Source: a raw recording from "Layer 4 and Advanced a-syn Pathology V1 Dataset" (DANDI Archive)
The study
Alpha-synuclein preformed fibrils, which seed Lewy-like aggregates, were injected into mouse primary visual cortex (V1). Neuronal calcium was then imaged in vivo, in layer 4 (Scnn1a-Cre:GCaMP8s mice, 3-6 months after injection) and at an advanced stage of pathology (Thy1-jRGECO1a mice, 11-13 months).

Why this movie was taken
It is one of many recordings collected to follow V1 activity. It shows live mouse 1388, 4 months after injection; the file does not say whether it received fibrils or was a control. The run is labelled DG, read as drifting gratings; stimulus times are not stored. Two-photon imaging of GCaMP8s, targeted mainly to layer 4 excitatory neurons; it brightens when they fire and does not label aggregates. Left: fluorescence. Right: rise above each pixel's 30th percentile in this clip (dF/F, black 0% to white +76%); fine speckle is noise and embossed edges are tissue motion. Raw frames 357-956 of 1500, acquired at 10 Hz, 4 averaged per frame: 150 frames, 0-59.6 s of clip time. Frames are rigidly aligned, smoothed and shown at fixed contrast; bleaching is not corrected. Brief events are blurred by averaging. Scale not recorded; the picture may be rotated or mirrored.

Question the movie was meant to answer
Which cells in this field change in fluorescence during the run, when and how often, and are any changes shared between cells?

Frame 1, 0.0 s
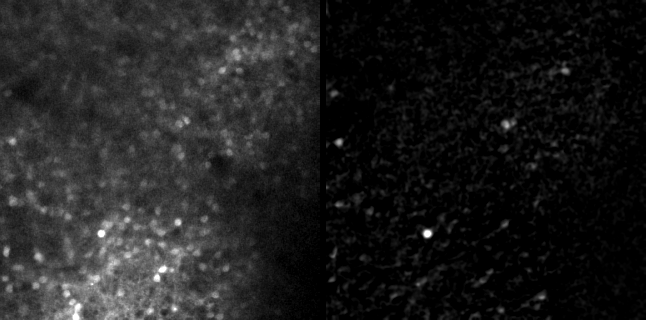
Layer 4 excitatory neurons of mouse primary visual cortex receive thalamic input from the eye and pass it on to neighbouring layers. When one fires, voltage-gated channels admit calcium, which binds GCaMP8s and brightens the cell body; the signal fades over some hundreds of milliseconds as pumps and buffers clear the calcium. In healthy V1, drifting gratings drive sparse subsets of cells tuned to orientation and direction, while arousal and locomotion shift many cells together. This run asks which cells respond, how often, and whether they do so jointly; the mouse may or may not carry synuclein seeds, and no aggregates are labelled.

Labelled somata crowd into one dense patch and a looser band on the opposite side, while the tissue between and beside them is dim, probably from uneven expression, depth or overlying vessels. Resting brightness mixes indicator level with calcium, so bright cells need not be active. At this moment activity is sparse: one neuron at the margin of the dense patch is far above its own baseline, so it has probably just fired a burst. A pair of adjacent cells mid-field and a few scattered others are modestly raised. Most somata sit near baseline, and the elongated streaks in the dense patch look like tissue motion.

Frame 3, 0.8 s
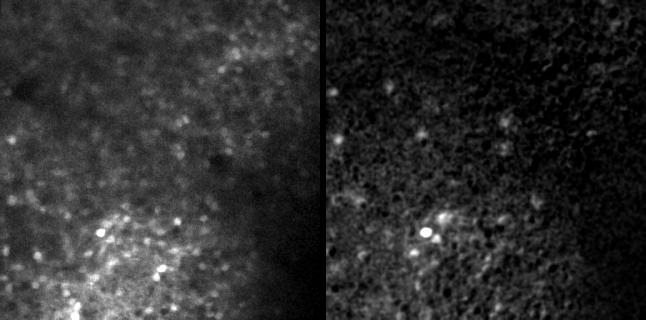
A local group of layer 4 neurons has joined the already active cell at the margin of the dense patch. That cell stays far above baseline throughout; since a GCaMP8s transient from a brief burst should fade within this time, it is probably still firing. A neighbour begins to rise by 0.4 s and is brighter at 0.8 s, when at least two more beside it stand out. Shared thalamic drive or recurrent excitation could recruit them together, but without stimulus times neither can be assigned. The mid-field pair stays raised at 0.4 s, then weakens, so activity is not rising everywhere.

Between the somata, the diffuse signal also climbs, most clearly around the dense patch, which could reflect calcium in many dendrites and axons at once. However, the tissue has shifted slightly and the somata look softer, with dark spots where some sit. A small focus change may therefore contribute to this background rise and to the weaker neighbours.

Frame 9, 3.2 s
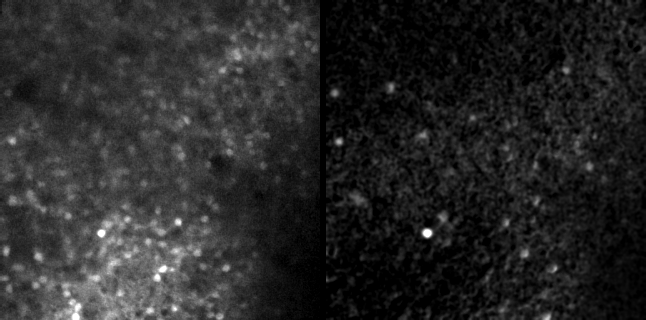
The local group around the persistently active neuron breaks up, each cell on its own schedule, so their calcium rises overlapped without being locked together. Two neighbours, brightest at 0.8 s, are nearly back to baseline by 1.6-2.0 s, as expected once firing stops and calcium is cleared. The third peaks around 1.2-1.6 s and sinks slowly to a faint glow by 3.2 s, probably sustained by further spikes. The central cell stays at the display ceiling, although its bright footprint shrinks slightly, so its calcium may be starting to fall.

Meanwhile, other neurons take over: one mid-field cell rises at 1.6 s and fades, a cell in the looser band appears from 2.0 s, and cells on the far side of the dense patch brighten around 2.4 s. This staggered turnover could reflect tuned cells following a changing stimulus or spontaneous activity. The diffuse rise shifts from the dense patch toward the looser band, but tissue motion, clear at 2.4 s, could produce that.

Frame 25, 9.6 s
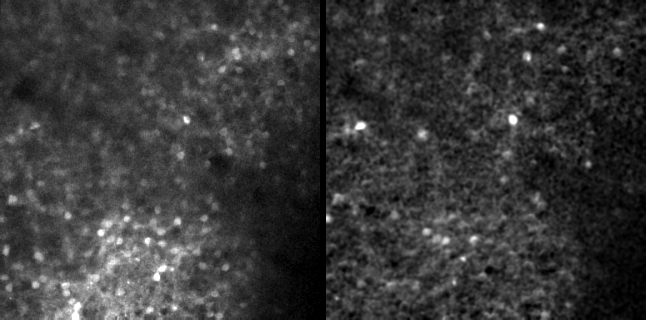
The long-active neuron at the margin of the dense patch winds down in steps. Its GCaMP8s signal leaves the ceiling around 4.0 s, holds at an intermediate level from 4.8 to 8.0 s, dips at 8.8 s and is recovering by 9.6 s. That is too slow for calcium clearance after one burst, so its firing probably tapered and then picked up again. A close neighbour switches on between 4.4 and 4.8 s, with a short streak leaving its soma, probably a calcium-filled dendrite. It stays high until about 7.2 s, falls to roughly half by 8.0-8.8 s and then also revives. The pair overlaps, but one is falling as the other rises, which argues against tightly locked firing.

Between 6.0 and 6.8 s the diffuse signal rises across the field, about four seconds after the rise at 2.4 s. Another neuron on the dense patch's flank and one beyond the vessel-like gap peak with it, and the cell beside the gap joins more weakly, so a shared drive is likely. After a quieter spell near 8.8 s, a mid-field neuron, modestly raised at 5.2 s, brightens strongly by 9.6 s, as do a distant cell on its opposite flank and two near the looser band. The diffuse signal is climbing again; the dark spots are mostly somata that rise less than their surroundings, as silent cells in active neuropil would.

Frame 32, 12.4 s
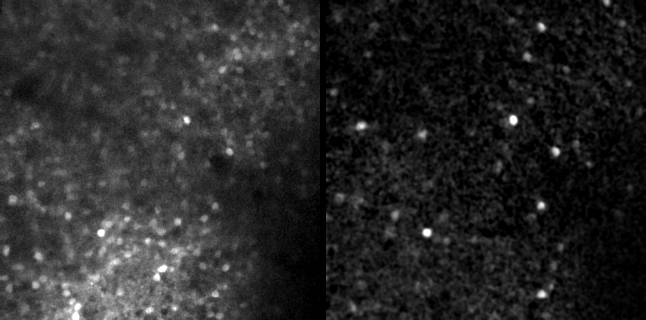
Layer 4 enters its most active spell so far: the diffuse signal peaks at 10.0-11.2 s, and around 10.8 s some twenty neurons stand well above their surroundings. In the dense patch, the long-active margin neuron and its close neighbour revive together with a third cell by 10.0 s, but then diverge. The neighbour fades through 12.0 s, the third cell is nearly gone by then, and the margin neuron returns to the display ceiling and stays there through 12.4 s, its second long bout. They may share an input that starts them, with tuning or local inhibition deciding how long each responds. The bright mid-field neuron stays at the ceiling for the whole interval, too long for one brief burst, so it probably keeps spiking. The cell beside the dark, vessel-like gap jumps up at 10.8 s and another near the dense patch's flank at 11.2 s; both remain raised.

The diffuse signal collapses by 12.4 s while these somata stay bright, so their activity is not a by-product of it. Quiet somata keep their contrast through the rise, so changing neuropil calcium explains it better than a focus shift, though motion is evident at 11.6 s. This rise follows those at 2.4 and 6.8 s by roughly four seconds each time, which could reflect a repeated stimulus.

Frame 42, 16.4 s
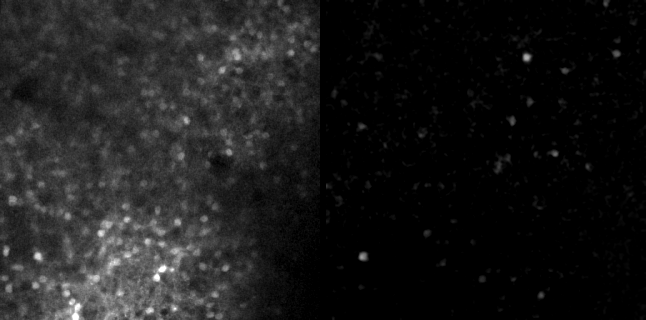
Layer 4 swaps its active cells during another broad rise and then falls quiet. The diffuse signal climbs to a peak at 14.0 s, about four seconds after the last rise began to peak. A looser-band neuron that had already fired near 10-11 s strengthens again from 13.2 s, one beside the dense patch switches on at 14.0 s, and both stay high through 15.6 s, probably by repeated spiking. The cell beside the gap dips at 13.2 s and rebounds to the ceiling by 14.0 s, suggesting renewed firing. One of a close pair at mid-field peaks at 14.0 s and its weaker partner at 14.4 s; both fade by 15.6 s, as brief bursts would.

The mid-field neuron and the margin neuron, by contrast, stay high only to about 13.6 s and then decline together to weaker signals by 15.2 s, so they may be losing a shared drive.

At 16.4 s nearly all signals sink, and the background falls below its usual level. Resting somata keep their contrast and sharpness as this happens, so reduced calcium in dendrites and axons is a better explanation than a focus change.

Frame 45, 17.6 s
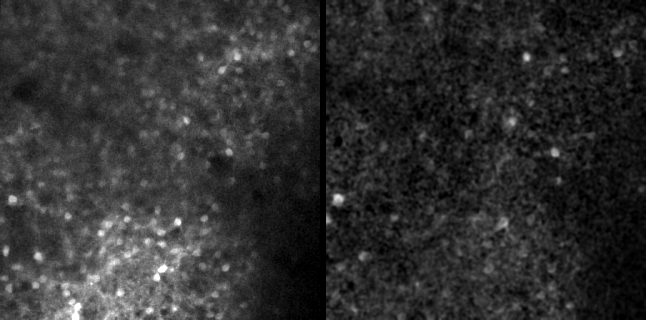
Layer 4 stays quiet for about a second, then enters a new active phase between 17.2 and 17.6 s. During the lull, the looser-band neuron and the one beside the dense patch remain raised above a low background, so their calcium outlasts most of their neighbours'. At 17.6 s the looser-band neuron strengthens again, while the dense-patch neighbour merely holds its level as its surroundings brighten, so it stands out less without having stopped.

A neuron at the field's edge, barely raised at 17.2 s, jumps to become one of the strongest signals at 17.6 s. The cell beside the vessel-like gap rebounds again, consistent with recurring bursts. The diffuse signal climbs across most of the field within the same 0.4 s, as a shared sensory or arousal drive to dendrites and axons might produce; in layer 2/3 of mouse V1, neuropil responds strongly and reliably to moving gratings (PMC5519560). Resting somata keep their contrast, so a focus shift is unlikely to be the cause. The elongated brightening at the dense patch's margin is less secure as firing.

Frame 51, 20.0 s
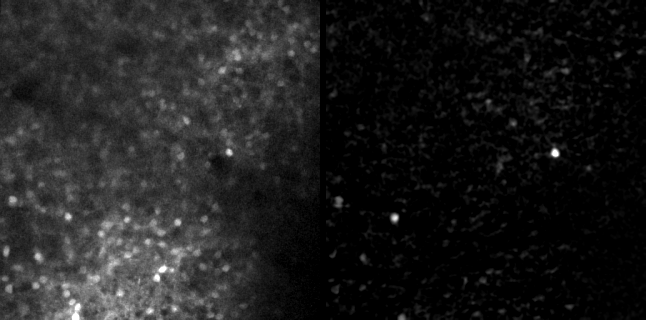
Two layer 4 neurons build up strong, lasting activity as the phase that began around 17.2 s ends elsewhere. The cell beside the vessel-like gap climbs from a modest level to the display ceiling by 18.4 s and is still bright at 20.0 s, so its earlier rebound has become its most sustained firing so far. A neuron on the flank of the dense patch ramps over about a second, reaching the ceiling at 18.8-19.2 s, then eases. A rise this gradual suggests accumulating spikes, and a faint trail below its soma may be a calcium-filled dendrite. Their staggered starts suggest overlapping drive rather than locked firing.

The looser-band neuron fades through 19.2 s, and the edge neuron drops sharply after it. The diffuse signal lasts until 19.2 s, then collapses by 20.0 s, first around the dense patch. Reduced shared input could explain this, but motion streaks there at 19.2-19.6 s keep a focus shift possible. The two bright somata outlast it, so their signals are cell-specific.

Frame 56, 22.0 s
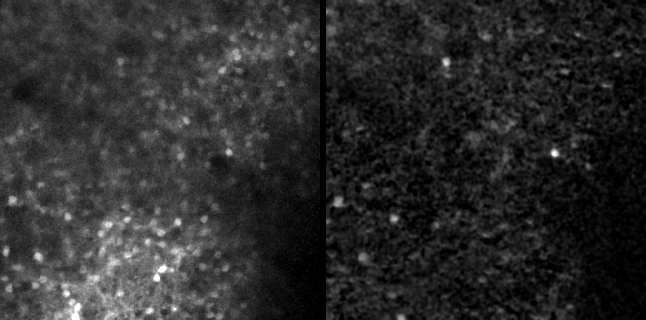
Layer 4 passes through a second lull, then begins a new active phase at about 21.6 s, four seconds after the one at 17.6 s. From 20.0 to 21.2 s the diffuse signal nearly vanishes, and the neurons that had been firing strongly decline as spiking tapers and calcium is cleared. The cell on the flank of the dense patch sinks to a weak level and the cell beside the vessel-like gap dims.

Several members of the last phase then revive together. The gap and flank cells brighten at 21.6-22.0 s, the edge neuron strengthens, and the neuron beside the dense patch, silent during the lull, is clearly raised by 22.0 s. These rises exceed the change around them, so shared drive is probably reaching some of the same neurons again.

At 22.0 s a previously silent neuron in the sparsely labelled tissue jumps up within 0.4 s, and its soma becomes visible in the fluorescence itself, so it has probably just fired a burst. The diffuse rise starts one frame earlier, consistent with a common sensory or arousal drive that pushes only a few cells into strong firing.

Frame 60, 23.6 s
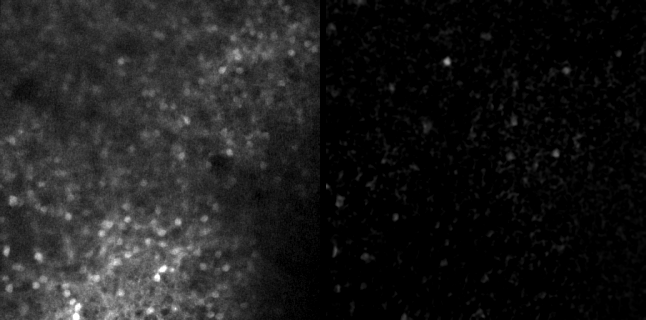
The active phase that began near 21.6 s is brief: layer 4 peaks around 22.4 s and is nearly silent by 23.6 s. The newly recruited neuron in the sparsely labelled tissue reaches the display ceiling at 22.4-22.8 s, then falls steadily but stays the strongest signal. A few spikes after its first burst, followed by calcium clearance, would explain this. The edge neuron, the flank cell and the neuron beside the dense patch all peak together at 22.4 s and sink to faint traces, which suggests a shared recruitment.

The cell beside the vessel-like gap starts dimming by 22.4 s, while the diffuse signal is still rising, so its decline probably reflects reduced firing of its own. The diffuse signal lasts through 22.8 s, then collapses below its usual level. The tissue moves at 22.8-23.2 s, but somata are no crisper afterwards, so withdrawal of shared input to dendrites and axons is the likelier cause. A faint elongated mid-field brightening at 22.4 s is too ambiguous to count as firing.

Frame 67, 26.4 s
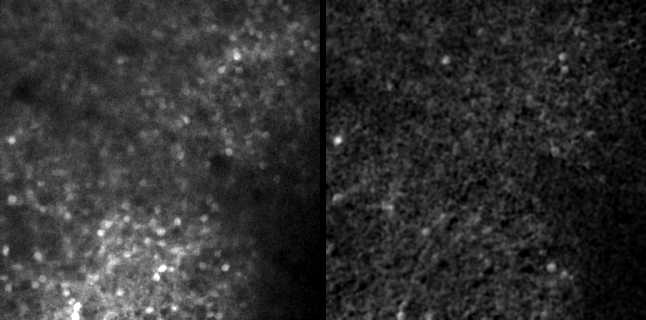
Layer 4 falls into its deepest lull yet, then enters another active phase between 24.8 and 25.6 s. From 24.0 to 24.8 s nearly every soma and the diffuse signal sit at or below their usual level, and the last neuron still raised, in the sparsely labelled tissue, fades out. The new phase builds in two steps, weak from 25.2 s and strong at 26.4 s, four seconds after the peak at 22.4 s. Diffuse peaks also fell near 14.0 and 18.4 s. Such spacing suits repeated grating presentations, although a slow arousal rhythm could also produce it.

The cells respond in sequence. A looser-band neuron is brightest at 25.6 s and largely fades by 26.4 s, like a brief burst, while its weaker neighbour stays modestly raised. A neuron at the opposite edge of the field strengthens through 26.4 s, probably by continued spiking. By then a cell flanking the dense patch has risen, and the sparse-tissue neuron has brightened again. Dark spots in the dense patch at 26.4 s are somata that rise less than the neuropil around them, so they look like silent cells and need no focus shift.

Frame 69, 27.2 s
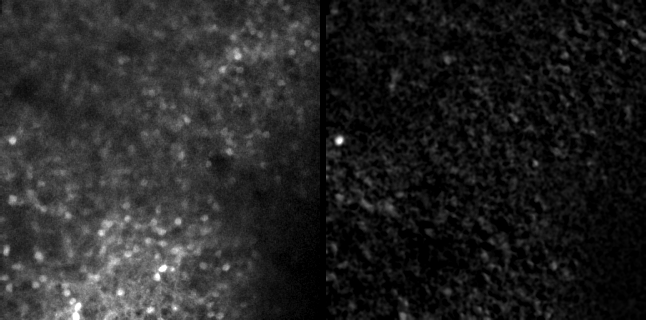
This active phase ends in layer 4 between 26.8 and 27.2 s, leaving one neuron firing strongly. The diffuse signal and most raised somata hold through 26.8 s, then fall together within 0.4 s. The cell flanking the dense patch, the sparse-tissue neuron and another at the dense patch's margin drop to faint traces, and the cell beside the vessel-like gap, modestly raised at 26.8 s, also fades. Withdrawal of a shared drive would fit, with this phase lasting roughly as long as the earlier ones. However, embossed edges appear across the field at 27.2 s, so tissue motion probably exaggerates how abrupt and synchronous the drop looks.

The neuron at the field's edge behaves differently: it peaks at 26.4-26.8 s and has only begun to ease by 27.2 s, still near the display ceiling while its surroundings darken. Its calcium is therefore cell-specific, probably sustained by continued spiking, as in earlier cells that outlasted the diffuse signal.

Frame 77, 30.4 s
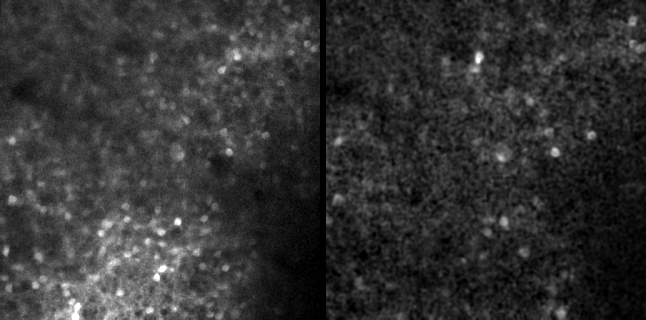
Layer 4 activity moves to a local group during the lull, then another broad phase starts between 30.0 and 30.4 s. The edge neuron declines through 27.6 s and drops to a weak signal by 28.0 s, so its firing probably tapered off. Several neurons on the flank of the dense patch have risen by 28.4 s and peak at different moments between 28.8 and 29.6 s; most weaken by 30.0 s. They do so while much of the field is unusually dark, so firing is not confined to the field-wide phases; shared tuning or local excitation could link them.

By 30.4 s the diffuse signal has climbed everywhere. A different neuron in the sparsely labelled tissue from the one at 22 s jumps to the ceiling, probably from a burst, and the cell beside the vessel-like gap and its neighbour brighten. This onset is abrupt where the last one was gradual, but the diffuse peaks at 22.4, 26.4 and 30.4 s are four seconds apart, which strengthens the case for a repeated stimulus. Resting somata keep their contrast, so a focus shift is unlikely to explain the rise.

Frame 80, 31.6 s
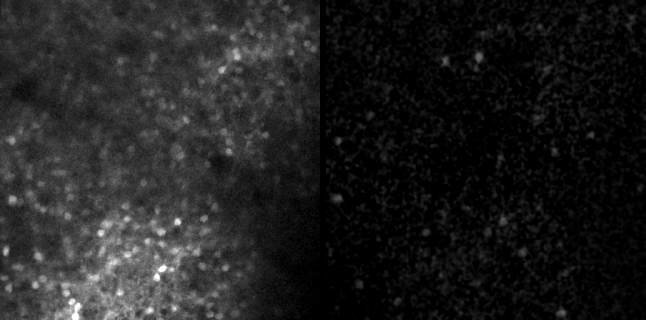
The broad phase that began near 30.4 s is short: layer 4 winds down over about a second, and the field is nearly silent by 31.6 s. The diffuse signal weakens stepwise from 30.8 s. This decline is smoother than the abrupt drop at 27.2 s, with no obvious motion and no loss of soma sharpness, so fading shared input and calcium clearance explain it well.

The neurons do not all follow the background. The sparse-tissue neuron holds near the display ceiling through 30.8 s, then decays to a weak remnant, as expected when a burst ends. Its neighbour, the sparse-tissue cell that burst at 22 s, and a looser-band cell strengthen at 30.8 s while the diffuse signal is already falling, so they were probably recruited late by drive of their own; the looser-band cell has almost gone by 31.6 s. The cell beside the vessel-like gap falls steadily from 30.4 s. Two cells at the field's opposite edge also peak at 30.8 s and hold through 31.2 s, one remaining modestly raised.

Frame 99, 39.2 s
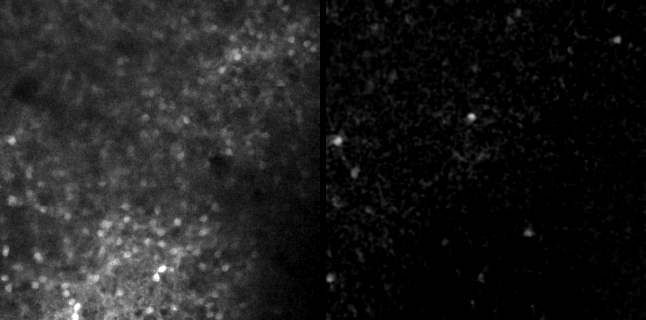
Layer 4 passes through one broad phase at 32.8 s and another at 38.4-38.8 s, with only a brief, weak rise at 34.8 s between them. The rises at 34.8 and 38.8 s keep roughly the four-second beat of 22.4, 26.4 and 30.4 s, as repeated gratings would. The one at 32.8 s falls off that beat, so arousal or spontaneous drive probably adds to it. Motion streaks in the dense patch make the interval from 34.0 to 35.6 s less certain.

At 32.8 s one neuron on the dense patch's flank, active in the group near 29.6 s, peaks with weaker neighbours and fades by 35.2 s. One of the two edge cells from the last phase peaks at 34.8 s with the weak rise, then outlasts it briefly. At 38.4-38.8 s a dense-patch flank cell and one beyond the looser band stand out above the diffuse signal.

By 39.2 s the background has dropped below its usual level, with no loss of soma sharpness. A mid-field neuron reaches its peak only then, and the second edge cell is also strongest, so their calcium rises are cell-specific.

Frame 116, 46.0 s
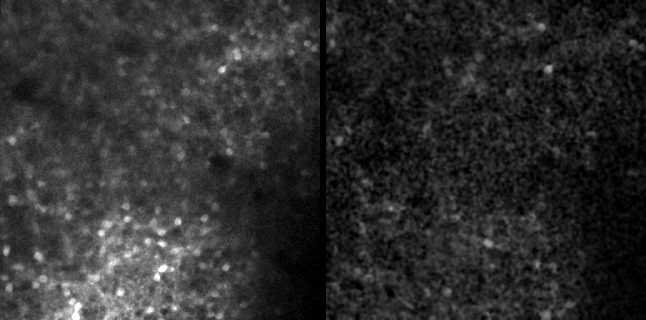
Layer 4 goes through three more rises: one at 40.4 s confined mainly to the dense patch, a weak one at 42.4-42.8 s, and a widespread one at 46.0 s, with quiet troughs at 40.8 and 43.6-44.4 s. The last two keep roughly the four-second beat; the first does not. At 40.4 s three neurons near the dense patch's border stand well above the diffuse signal: the margin neuron from the start of the clip and two flank cells that fired near 29 s. By 41.6 s only faint traces remain, consistent with brief bursts followed by calcium clearance. Another cell at the patch's far margin peaks at 41.6 s, though motion streaks blur that moment.

The mid-field neuron and an edge cell seen at 39.2 s return with the weak rise at 42.8-43.2 s and fade as the field darkens. Soma sharpness is unchanged, so recurrent firing is likelier than a recurring focus position.

At 44.8 s two close pairs in the patch brighten modestly, before the diffuse signal is widespread. A looser-band neuron is raised from 45.2 s, and by 46.0 s one of the four patch cells has strengthened. Shared drive is probably recruiting partly different cells each time.

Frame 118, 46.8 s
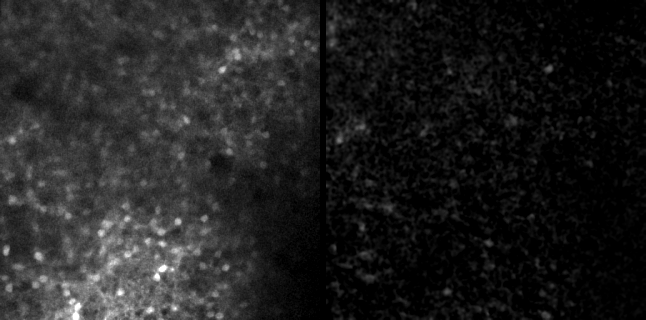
Layer 4's latest broad phase ends almost as soon as it develops: the diffuse signal is widespread at 46.0 s, somewhat weaker at 46.4 s, and mostly gone by 46.8 s. Fading input to many dendrites and axons, followed by calcium clearance, would explain the fall. Resting somata keep the same contrast and sharpness from 46.0 to 46.8 s and the tissue is steady, so a focus change is unlikely to have made the drop.

Individual neurons fade on different schedules. The dense-patch cell that had just strengthened is already weaker at 46.4 s, while the background is still raised, so its firing probably stopped first; a faint neighbour appears beside it then and also fades. The looser-band neuron holds through 46.4 s and remains the clearest signal at 46.8 s, though dimmer, probably because it fired later or longer. Two cells near the field's edge stand out together at 46.4 s and persist faintly, a modest late rise that may be shared.

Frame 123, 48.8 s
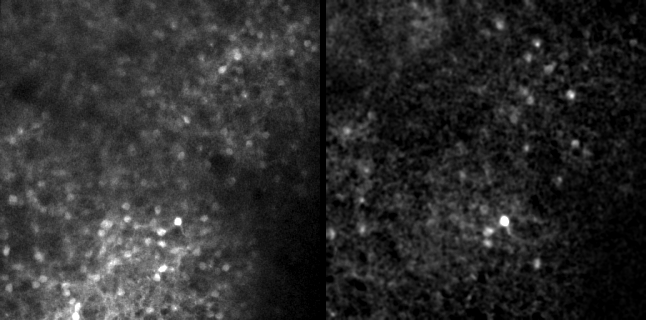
Layer 4 leaves a near-silent trough at 47.2 s and builds a new broad phase in two steps. The diffuse signal rises weakly at 47.6 s, eases at 48.0 s and climbs again through 48.8 s, so shared drive probably arrives unevenly.

Individual neurons join in sequence. A cell flanking the dense patch appears at 48.0 s and stays raised, then one beyond the vessel-like gap follows at 48.4 s. On the patch's flank, the neuron that fired near 29.6, 32.8 and 40.4 s is moderately raised at 48.4 s, jumps to the display ceiling by 48.8 s and brightens in the fluorescence itself, as a strong burst would produce. A short process leaving it, probably a calcium-filled dendrite, is already visible at 48.4 s. Two close neighbours are also raised, one of them a partner in the earlier bouts, which suggests that the same local group is recruited repeatedly. Several looser-band somata stand out at 48.8 s.

The edge pair seen at 46.4 s persists throughout, brightest around 48.4 s. Dark spots in the dense patch are mostly somata that stay near their own baseline while the neuropil brightens, so they do not by themselves show a focus shift.

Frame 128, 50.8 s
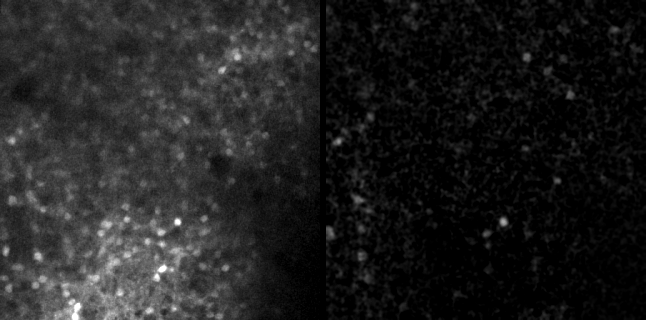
Layer 4's broad phase goes through a second surge and then collapses, while the strongest flank neuron's burst runs its course. The diffuse signal dips at 49.2 s, recovers to a peak at 50.0 s, four seconds after the one at 46.0 s, and is nearly gone by 50.8 s, again suggesting that shared drive arrives in pulses.

The flank neuron stays at the display ceiling through 50.0 s, probably by repeated spiking, is only slightly lower at 50.4 s and falls to a moderate signal by 50.8 s. The ceiling hides any earlier change, but its dendrite-like process fades into the rising background by 50.0 s. One close neighbour peaks around 49.6 s and the other fades earlier, so this group overlaps without being locked together.

Several looser-band neurons and a cell on the far side of the vessel-like gap strengthen around 49.6 s and weaken by 50.4 s; the cell beside the gap that had fired so often earlier stays quiet. An edge neuron rises at 50.0-50.4 s and persists as the background collapses, a late recruitment that is probably its own firing.

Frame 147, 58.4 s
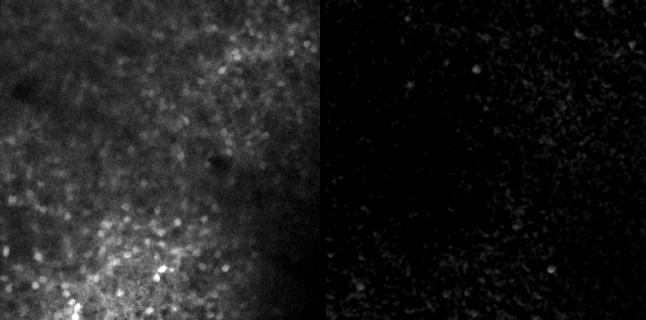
Layer 4 passes through one more broad phase and then a long lull that ends in only a weak, patchy recovery. The diffuse signal is widespread again at 52.0-52.4 s, scarcely a second after the last collapse and off the four-second beat, so other drive probably adds here. One looser-band neuron, already raised at 50.8 s, peaks with it while neighbours stay modest. All are weaker by 53.2 s, suggesting shared drive with unequal recruitment.

The flank neuron fades through 53.2 s and is lost by 54.4 s, ending its long firing bout. Nearly every cell is then quiet through 56.8 s, except one beyond the looser band that brightens briefly at 54.8 s with at most a faint change around it. The trough is no deeper than the one at 24.0 s, so bleaching is not needed to explain it; the strong four-second rises have lapsed.

At 57.2 s the diffuse signal returns weakly, and a neuron in the sparse tissue brightens. It remains raised at 58.4 s as the background falls, so its calcium is probably its own, as is that of a dense-patch flank cell that now stands out. Cells at the looser band's far corner brighten too, but streaks there suggest motion.

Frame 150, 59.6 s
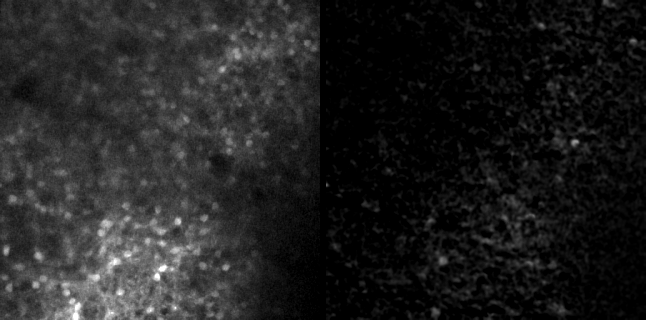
Layer 4 drops back into a trough and then begins a small, patchy rise just as the clip ends. The diffuse signal nearly vanishes by 59.2 s and climbs at 59.6 s only over the dense patch and the looser band, while the sparse tissue stays below its usual level. Shared drive to dendrites and axons could do this, but some somata darken and the tissue shifts, so motion or focus may contribute, and one frame cannot confirm a new phase.

Two neurons become raised around this time: one in the dense patch from 58.8 s, and one near the vessel-like gap that appears by 59.2 s and strengthens at 59.6 s. Their early starts suggest firing of their own. The flank cell stays raised through the trough, then weakens as the background climbs, while the sparse-tissue neuron is fading. Across the clip, most broad rises have followed a beat of about four seconds, with some off-beat rises and a lapse in the last few seconds, while the neurons that stand out change and keep their own schedules.

